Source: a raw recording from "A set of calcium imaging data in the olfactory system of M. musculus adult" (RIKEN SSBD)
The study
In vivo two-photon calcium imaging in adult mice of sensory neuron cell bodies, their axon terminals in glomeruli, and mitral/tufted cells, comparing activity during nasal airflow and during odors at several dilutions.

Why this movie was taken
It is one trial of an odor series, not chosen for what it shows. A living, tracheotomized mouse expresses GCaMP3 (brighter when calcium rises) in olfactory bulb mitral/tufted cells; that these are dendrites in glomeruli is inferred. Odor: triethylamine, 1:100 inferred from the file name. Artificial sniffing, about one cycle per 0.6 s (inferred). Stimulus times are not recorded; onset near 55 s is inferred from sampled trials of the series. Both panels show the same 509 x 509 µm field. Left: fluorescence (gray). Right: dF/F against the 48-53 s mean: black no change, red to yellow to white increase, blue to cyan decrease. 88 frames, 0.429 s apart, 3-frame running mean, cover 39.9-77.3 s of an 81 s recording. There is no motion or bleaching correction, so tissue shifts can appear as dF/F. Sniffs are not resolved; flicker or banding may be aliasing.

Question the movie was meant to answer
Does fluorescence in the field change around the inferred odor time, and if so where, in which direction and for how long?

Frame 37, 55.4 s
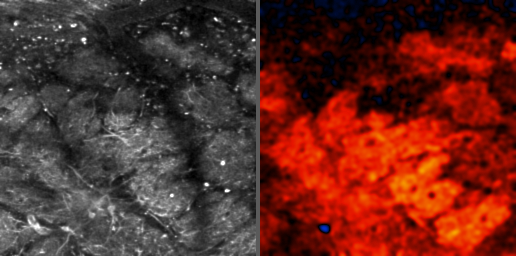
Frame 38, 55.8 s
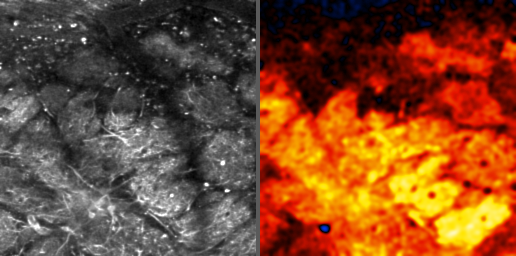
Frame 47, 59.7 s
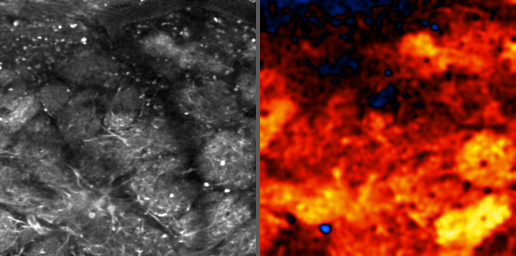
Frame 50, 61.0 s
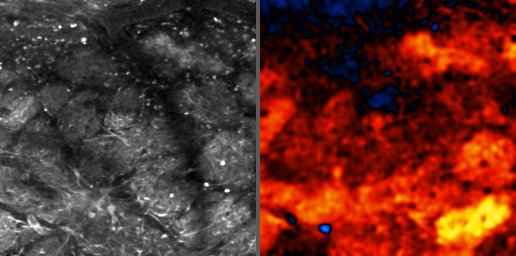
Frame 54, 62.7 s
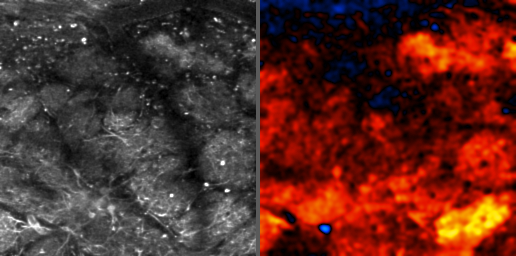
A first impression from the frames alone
A glomerulus excited by the odor falls below its pre-odor calcium level after the switch and stays low for about 9 s. Seen: the tufts rise at about half the strength of the main cluster at 55.4 s, approach reference at 67.4 s, and are about 10% below it by 68.3 s across most of the neuropil, with only partial recovery by 77.3 s. The dip has the glomerulus's outline and sharp borders. It hardly changes as the round neighbour fades or the elongated neighbour rises, so it does not behave like simple lateral inhibition from either. Inference: these tufts had standing airflow-driven or spontaneous input, which is lost through terminal adaptation, presynaptic inhibition or slow local inhibition. According to the notes, both repeat trials show the same suppressed glomerulus.

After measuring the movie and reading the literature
Odor-excited glomerulus dips below its resting calcium afterwards
In 3 of 3 recordings of one mouse olfactory bulb field, a glomerulus that brightens during an odor drops abruptly below its pre-odor level when the odor apparently ends; it stands out from the rest of the field for at least about 2 seconds, and in one recording for at least 9.

The cause could not be tested here: there are no blanks, airflow-off trials, terminal imaging or reference channel. What can be tested is whether one glomerulus, across the dark gap and between a round and an elongated neighbour, falls below its resting level after triethylamine.

It does, in 3 of 3 trials. In the main movie it holds about +26% late in the odor, drops within 2-3 frames to -18% at 68.2 s and averages -16% to 71.5 s; the other trials average -26% and -10%. The pixels that rose most with odor fell furthest, and the pattern repeats between trials, as expected for calcium in the same processes.

The duration must be narrowed. The trace stays low to the end of the main movie, but compared with 296 other discs it is exceptional to the end in only 1 of 3 trials; to 74 s in the main movie and 70 s in the third. Later the round and left glomeruli are also below reference, so a slow general decline probably contributes. A bottom-left patch and an upper-left edge strip undershoot too. Texture weakens more here than in comparison regions, so a small focus effect is not excluded, although the step timing and the opposite sign next door argue against it as the main cause. The running mean and the ratio could not by themselves have made the early dip.

The reader's inference of standing airflow drive has partial support. Sniffs should alias to 0.66 Hz, and this rhythm is present before odor here and in 4 of the 11 other measured regions. It continues after the odor, most clearly in the elongated and bottom-right glomeruli. But it does not vanish in the dip, and only 1 of the 5 sniff-modulated regions shows a sustained undershoot, so loss of airflow drive alone is not enough. That this rhythm is the sniff is inferred.

The reader's case against lateral inhibition is half right. The dip does not mirror the round neighbour's decay, but its onset coincides with that neighbour's brief off-bump in 3 of 3 trials. Slow inhibition, reduced input or a valve disturbance as trigger all remain open.

The source paper could not be read. The nearest paper opened, PMC13066794, already reports seconds-long suppression of odor-activated mitral/tufted glomeruli after odor; PMC8059884 links suppressed calcium to lower glutamate. I call this real, repeatable in one field, and a new case of a known kind. Its selectivity among sniff-modulated glomeruli is the only part I did not find in print, and it rests on five hand-drawn regions.

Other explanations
These overlap, so the figures do not sum to 100%.

1. Reduced sensory input (receptor-neuron adaptation or presynaptic inhibition), about 30%. For: pre-odor sniff rhythm; in print, suppressed mitral/tufted calcium nearly always accompanies lower glutamate. Against: 4 of 5 sniff-modulated regions, all excited by odor or airflow, show no sustained undershoot.

2. Postsynaptic, lateral or intrinsic suppression (inverted off response), about 30%. For: simultaneous off-bump of the round neighbour in 3 of 3 trials; published off responses have this sign. Against fast inhibition from that neighbour: in the main movie it falls from +40 to -4% between 69.1 and 72.5 s while the dip moves from -16 to -15%. Slow inhibition launched at the switch is not excluded. The later correlation (-0.66 to -0.74) may only reflect opposite slow trends.

3. Airflow or pressure disturbance at the valve switch as trigger, about 15%. For: transients of both signs across the field in 3 of 3 trials. Against as sole cause: the dip outlasts them.

4. Focus, motion, blood-related or brightness artefact, about 12%. For: texture weakens most here; an upper-left edge strip also falls 5-13%; resting brightness of that strip falls across trials (65, 49, 39). Against: step timing, glomerular outline, opposite sign next door, match to odor-activated pixels.

5. Slow baseline decline, about 10% for the early dip but likely to contribute after about 72-74 s, when the round and left glomeruli are also below reference. Against for the early dip: 40-48 s is only 0.7-1.9% above reference.

6. Indicator undershoot after load, about 5%. Against: the lower-right glomerulus peaks about 3 times higher and does not undershoot early. The round one (1.4-3.4 times higher) does go 4-10% below reference late, so this is not excluded for the late phase.

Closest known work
Nearest: PMC13066794 (passages opened). Same: two-photon imaging of mouse mitral/tufted dendrites in glomeruli; glomeruli active during odor are suppressed after it, others turn on, for seconds. Differs: GCaMP6f, 5 s odors, population analysis; no sniff-modulated baseline or triethylamine in the passages read. What is left as new is only this instance, plus the observation that 1 of 5 sniff-modulated regions undershoots for seconds.

PMC8059884 (passages opened). Same: suppressed mitral/tufted calcium, nearly always with reduced glutamate. Differs: suppression measured from odor onset to 0.5 s after offset.

PMC13116878 (passages opened). Same: glomerulus-specific basal calcium, partly airflow-driven. Differs: awake, steady state; no off undershoot in the passages read.

PMC6597857 (passages opened). Same: artificial inhalation; detection of suppression depends on baseline activity. Differs: inhalation-triggered, not post-odor.

PMC4585128 (opened, a check: no match for undershoot or offset terms). Its abstract attributes habituation after 30 s odor to reduced peripheral input.

PMC3578271 (abstract only). Offset coding by juxtaglomerular neurons.

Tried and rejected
Tissue shift: registration leaves the dip. Display scaling: gray and coloured panels agree. High reference period as cause of the early dip: 40-48 s is within 2% of it. Fast inhibition following the round neighbour: its decay is not mirrored. Pre-odor sniff rhythm as a pixel-wise predictor: no correlation. Dropped from my first draft: that only three glomeruli are sniff-modulated (a check gives five), that the dip is distinctive to the end in every trial (1 of 3), and that non-dipping neighbours lose as much texture (they lose less). Puncta test: first run returned no numbers, repeated; ambiguous inside the glomerulus in trial 4.

Processing: a 3-frame mean blurs the fall but cannot create a negative value by itself; an unsubtracted detector offset, if positive, would make the dip look smaller; the ratio to 48-53 s was tested above; the excerpt ends at 77.3 s, so recovery is unseen. Video compression cannot be checked.

